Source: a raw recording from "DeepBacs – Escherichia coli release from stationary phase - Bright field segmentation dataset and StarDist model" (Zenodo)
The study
The authors collected bright-field images of live wild-type E. coli MG1655 (CGSC #6300) from an overnight culture, outlined cells by hand in separate training and test images, and trained a StarDist network to segment them.

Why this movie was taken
It is one of seven live-cell time series deposited with the segmentation images. All seven share one condition; there is no separate control. Greyscale is transmitted light in one focal plane (100x 1.49 NA oil objective); there is no fluorescent marker. 20 frames at a nominal 2 min interval, 0 to 38 min after imaging began. The field is 480 x 480 px, about 51 µm wide at the authors' 0.106 µm per pixel (the file header says 0.158). The delay between release and the first frame, the medium, mounting and temperature are not given; no stimulus during imaging is recorded. The series was stabilised with StackReg and cropped to its centre, so drift is largely removed and cells near the edges may be cut off. Contrast is fixed throughout. Focus varies across the field and between frames, changing how dark or sharp cells look. A dark smudge at upper left and recurring specks are probably dirt in the optics.

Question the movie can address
What, if anything, changes in the size, shape, number and position of the cells during the recording?

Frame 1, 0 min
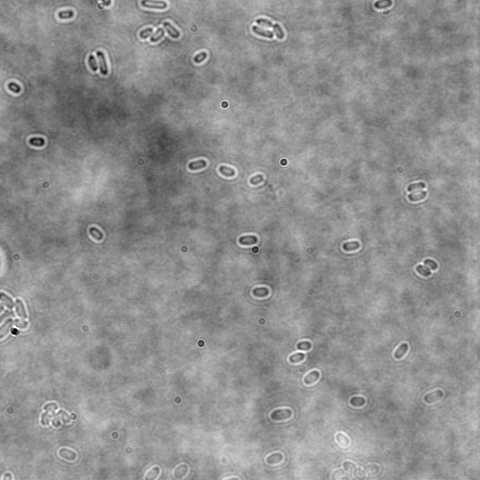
These are wild-type *E. coli* from an overnight culture, each a rod enclosed by a peptidoglycan wall between two membranes. As nutrients run out, such cells typically divide without regrowing between divisions (reductive division), and RpoS reprograms them for survival, with few active ribosomes and compacted nucleoids. Given fresh nutrients, they may pass through a lag with no visible growth, but this is not fixed: on rich medium, nearly all MG1655 cells from a 12 h culture began growing at once and sped up over about an hour, whereas older cultures contained delayed and non-growing cells (PMC8858994). MreB-guided synthesis inserts wall along the flanks, so rods mainly lengthen before FtsZ directs a septum at midcell. The series asks whether these cells resume growth within 38 minutes, and whether they do so together.

At this moment the population still looks close to stationary phase. Most cells are short, stubby rods, roughly 1.5 to 2 µm long and about 1 µm wide, and I see no clear midcell constriction in the isolated ones. A few are longer, near 2.5 µm, including one of the side-by-side pair near the upper left, so the starting sizes already vary. Of about fifty cells, counting those cut by the frame, roughly half lie singly; the others touch in pairs or small clusters, which could be recent sisters or cells that simply settled together. Paler cells toward the bottom are probably out of focus rather than physiologically different. One frame cannot show growth, and because the time since release is unknown, some cells may already have begun recovering.

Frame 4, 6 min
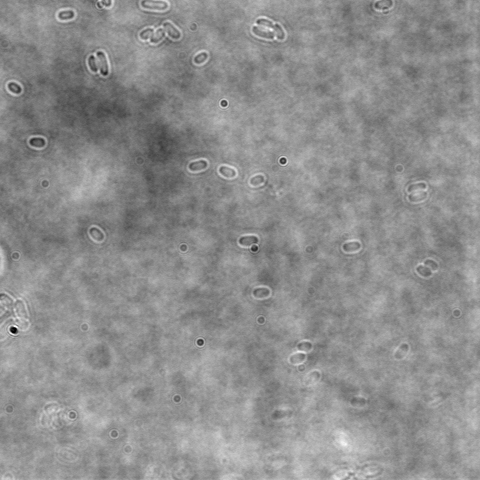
The cells show no resolved growth or division over these six minutes, which does not yet tell lag from slow growth. The isolated rods keep the same length and width to within a few hundredths of a micrometre, and I see no new midcell constriction or added cell. A 2 µm rod doubling every 30 min would have gained about 0.3 µm, so the population is not yet elongating at a fast, steady rate. The cell interiors pale and the outlines soften because focus is being lost, which could hide a gain of a few hundredths of a micrometre.

What happens inside meanwhile depends on the medium. In *E. coli* given arabinose minimal medium, cells first made enzymes for the new sugar without growing, and ribosomal promoters rose only as the cells began to enlarge; with glucose and amino acids the cells grew without a measurable delay (PMC3918108). The cells also hold their positions and orientations, with no swimming or tumbling, so they are probably held against a surface. The cells toward the bottom fade because focus is lost there, not because they lyse or leave.

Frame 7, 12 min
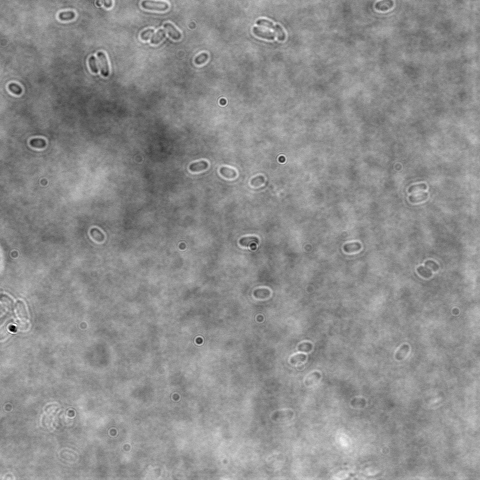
The cells are now elongating slowly, so the population has begun to grow or was already doing so. Focus at 6 and 12 min is closely similar, and all twelve isolated rods I could follow reliably are longer at 12 min, by about 0.03 µm on average, or just under 2%. Each gain is too small to trust alone, but the shared direction makes slow envelope growth likely. A 2 µm rod doubling every 30 min since the start would now be about 2.6 µm, a gain these cells clearly have not made. New wall is therefore probably entering the flanks at a small fraction of the rate of fast-growing cells, while synthesis capacity is still being built.

No cell develops a clear new constriction or separates, and the touching cells keep their arrangement. The dark body close to one central rod is not a bud or minicell, because it shifts together with the other specks. The faint cells toward the bottom are still as blurred as at 6 min, though their remaining outlines lie in the same places, which fits lost focus rather than lysis.

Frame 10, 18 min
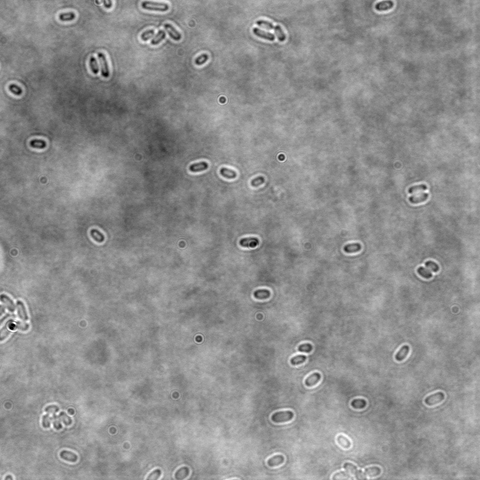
The population keeps growing very slowly, now 18 minutes into imaging. At comparable focus, the isolated rods gained about 0.05 µm between 6 and 16 min, each one of the twelve in the same direction, so the elongation first seen at 12 min continues. It remains far slower than exponential growth: a 2 µm rod doubling every 30 min from the start would now be about 3 µm, whereas these are still close to 2 µm. Slow lengthening in every measured rod, rather than in a few, suggests that most cells received the same growth-permitting conditions and responded in a similar way.

With focus recovered across the field at 18 min, the cells toward the bottom appear as intact rods, and the blurred group at lower left resolves into four or five short cells in contact. They were there before, so this is not a burst of division. The darker interiors follow focus rather than any new synthesis, and sharper focus also makes every outline look larger, so the apparent jump in size from 16 to 18 min should not be read as growth. I see no convincing new septum or separation. Growth capacity is probably still being built, which bright field cannot show.

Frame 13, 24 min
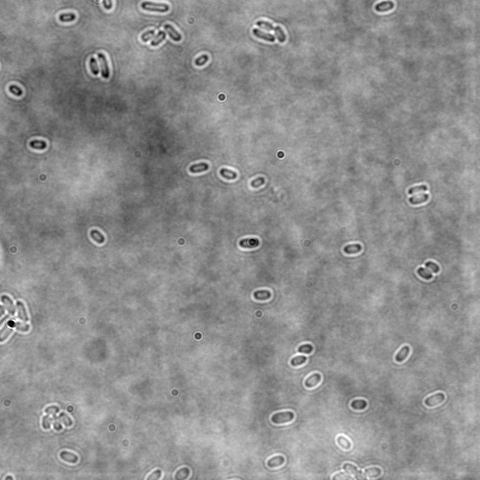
The cells continue to elongate slowly, with no sign of division. Focus at 18 and 24 min is closely matched, which makes these two frames a fair comparison. The isolated rods are on average about 0.035 µm longer at 24 min, nine of the twelve measurably so, with no change in width over this interval. That fits slow insertion of new wall along the flanks, although bright field shows only the lengthening and not the wall synthesis. A 2 µm rod doubling every 30 min would have gained about 0.3 µm in this interval, so the cells are growing at roughly a tenth of that rate.

No cell shows a convincing new septum or separates, and the clusters keep their members. The rods paled around 22 min, then regained their sharp outlines, so this was focus loss rather than lysis. Simple rehydration would be expected to finish early, so a gain still accumulating at 24 min favours real growth. The slow rate could mean a growth machinery still being rebuilt, poor nutrients or a cool stage; full dormancy no longer fits.

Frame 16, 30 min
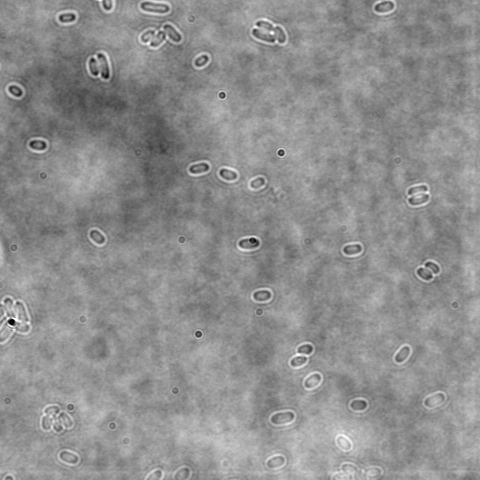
The cells are growing slowly, and one of them has visibly turned within its cluster. Focus at 0 and 30 min is matched, and all twelve isolated rods are longer at 30 min, by about 0.12 µm or 6%. At that average rate a rod would need about six hours to double in length, so none is near division yet. Outlines also look about 0.06 µm wider than at the start. In other *E. coli* resuspended in rich medium, width rose about 30 min before length (PMC13018629), so slight widening is plausible, but a small focus difference would have the same effect. The paling at 26 and softening at 30 min are focus, not swelling.

In the crowded group at the left edge, one rod that lay obliquely at 24 min stands more upright by 28 min and stays so at 30 min, while the isolated cells hold their places. Its apparent shortening comes from that turn and from cropping. Elongating neighbours pushing on it could cause the turn; loosened attachment is another possibility. No isolated cell forms a septum, and the pairs and trios keep their members.

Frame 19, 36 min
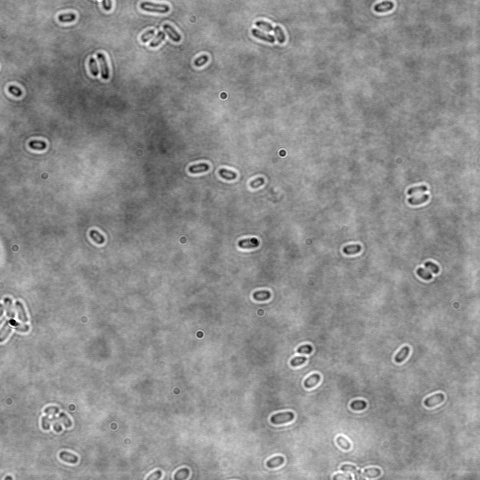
The cells go on elongating, and the effect now shows in crowded places as well as in single rods. Between 24 and 36 min, at similar sharp focus, all twelve isolated rods lengthen, by about 0.08 µm on average; part of that reflects slightly sharper focus at 36 min. None of the roughly fifty cells in view divides or breaks away from the rest, so growth is shared rather than led by a few early starters. The rods look darker than at 30 min because they sharpen at 32 min, pale at 34 and sharpen again at 36 together, which is focus rather than osmotic shrinkage or thickening cytoplasm.

Touching cells add an independent clue. Rods held against a surface and inserting new flank wall should push or slide past their neighbours. In the group cut by the bottom edge, one rod lies flatter at 36 min than it did at 24, and the rod that turned in the left-edge group keeps its new upright pose. Most pairs, the trios and the lower-left group hold their arrangement, as expected when each cell has gained less than a tenth of its length.

This resembles other overnight MG1655 cultures on rich medium, where cells started together and accelerated over about an hour (PMC8858994), although here growth is much slower than their maximum.

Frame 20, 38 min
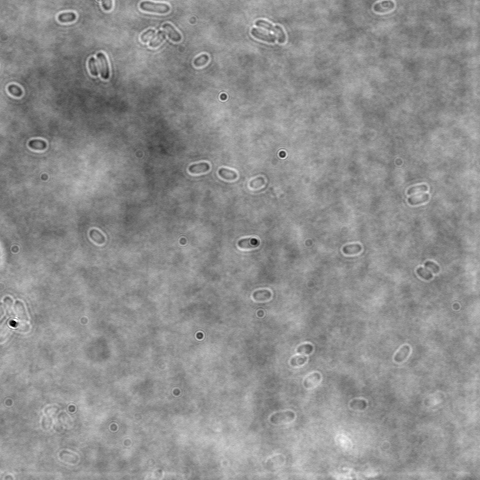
The cells end the recording longer than they began, without any division. Although focus is soft at 38 min, it was similarly soft at 6 min, and between those two times all twelve isolated rods lengthen, by about 0.17 µm or 8 to 9%. The isolated rods are still only a little over 2 µm, and most touching cells keep their partners and angles. Toward the bottom, neighbouring rods pale together in a graded band, as a tilted focal plane would produce; lysis would more likely strike scattered cells. The faint waist on one longer rod there was absent in the sharper view at 36 min, so I do not read it as a septum.

Across 38 minutes, then, number is unchanged, length rises slowly in every rod I could follow, and a couple of crowded rods reorient. Averaged over the recording, doubling in length would take roughly five hours, but the rate appears to rise, from about 0.003 to 0.006 or 0.007 µm per minute once focus is allowed for. That pattern fits cells leaving stationary phase, in the stage where they enlarge before their first division. Uniformly starved or nonviable cells would not be expected to lengthen steadily, although a few non-growing cells could be hidden among the blurred or touching ones.

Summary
An *E. coli* rod grows by inserting peptidoglycan along its flanks, then divides at a midcell septum. After an overnight culture, cells must regain growth capacity before either process speeds up. At 0 min about fifty mostly short rods, many near 2 µm, lie singly or in small clusters, and none swims away during the recording.

The cells grow slowly throughout. In frames with matched focus, all twelve reliably measured isolated rods lengthen: by about 0.12 µm (6%) from 0 to 30 min, and by 0.17 µm (8 to 9%) from 6 to 38 min. The gain continues after 24 min and probably accelerates. Isolated rods in the three other fields examined lengthen too, by 0.2 to 0.3 µm on average, so this is not peculiar to one field. I saw no convincing septum, separation or lysis. Fading at the bottom is focus loss. The population therefore behaves as if leaving stationary phase, in the stage of enlargement before division. Medium and temperature are unknown, so why growth is slow cannot be determined.

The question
Number does not change: I see no division, and isolated cells and cluster members keep their identities from 0 to 38 min wherever focus allows. Size rises: length increases by roughly 7 to 9% in typical isolated rods, with a doubling time of about four to six hours, far slower than a 30 min doubling. Shape shows no constriction. Outlines also widen by about 0.05 to 0.07 µm; early widening is reported in cells resuspended in rich medium (PMC13018629), but residual focus differences could produce it here. Position is nearly constant, with two exceptions: one rod in the left-edge group turns more upright by 28 min and stays so, and one in the group at the bottom edge lies flatter by 36 min. There is no control, so the cause of growth cannot be tested.

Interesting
1. Separate rods lengthen together, and seemingly faster with time. MG1655 from a 12 h culture likewise resumed growth nearly all at once on rich medium and accelerated over about an hour, whereas older cultures split into growing, delayed and non-growing cells (PMC8858994). A fairly young or undamaged culture could explain the uniformity. Confidence is high for lengthening and moderate for acceleration, because changing focus must be allowed for. Longer recording with z-stacks, spent-medium controls and a fluorescent D-amino acid label for new wall would test it.

2. The two rods that reorient both lie in crowded groups, while the isolated rods hold their places. Elongating neighbours may push them, although loosened attachment is possible. Confidence is high that the left-edge rod turns and low for the cause. Uncropped z-stacks with a membrane dye would help.

3. The sharp rods look darker near their poles than at midcell, and more so when focus is sharper. Because every measured rod shows it and it follows focus, diffraction is the likeliest cause; polar protein aggregates or nucleoid organisation could add to it. A DNA stain plus an IbpA aggregate reporter, imaged through focus, would distinguish these.

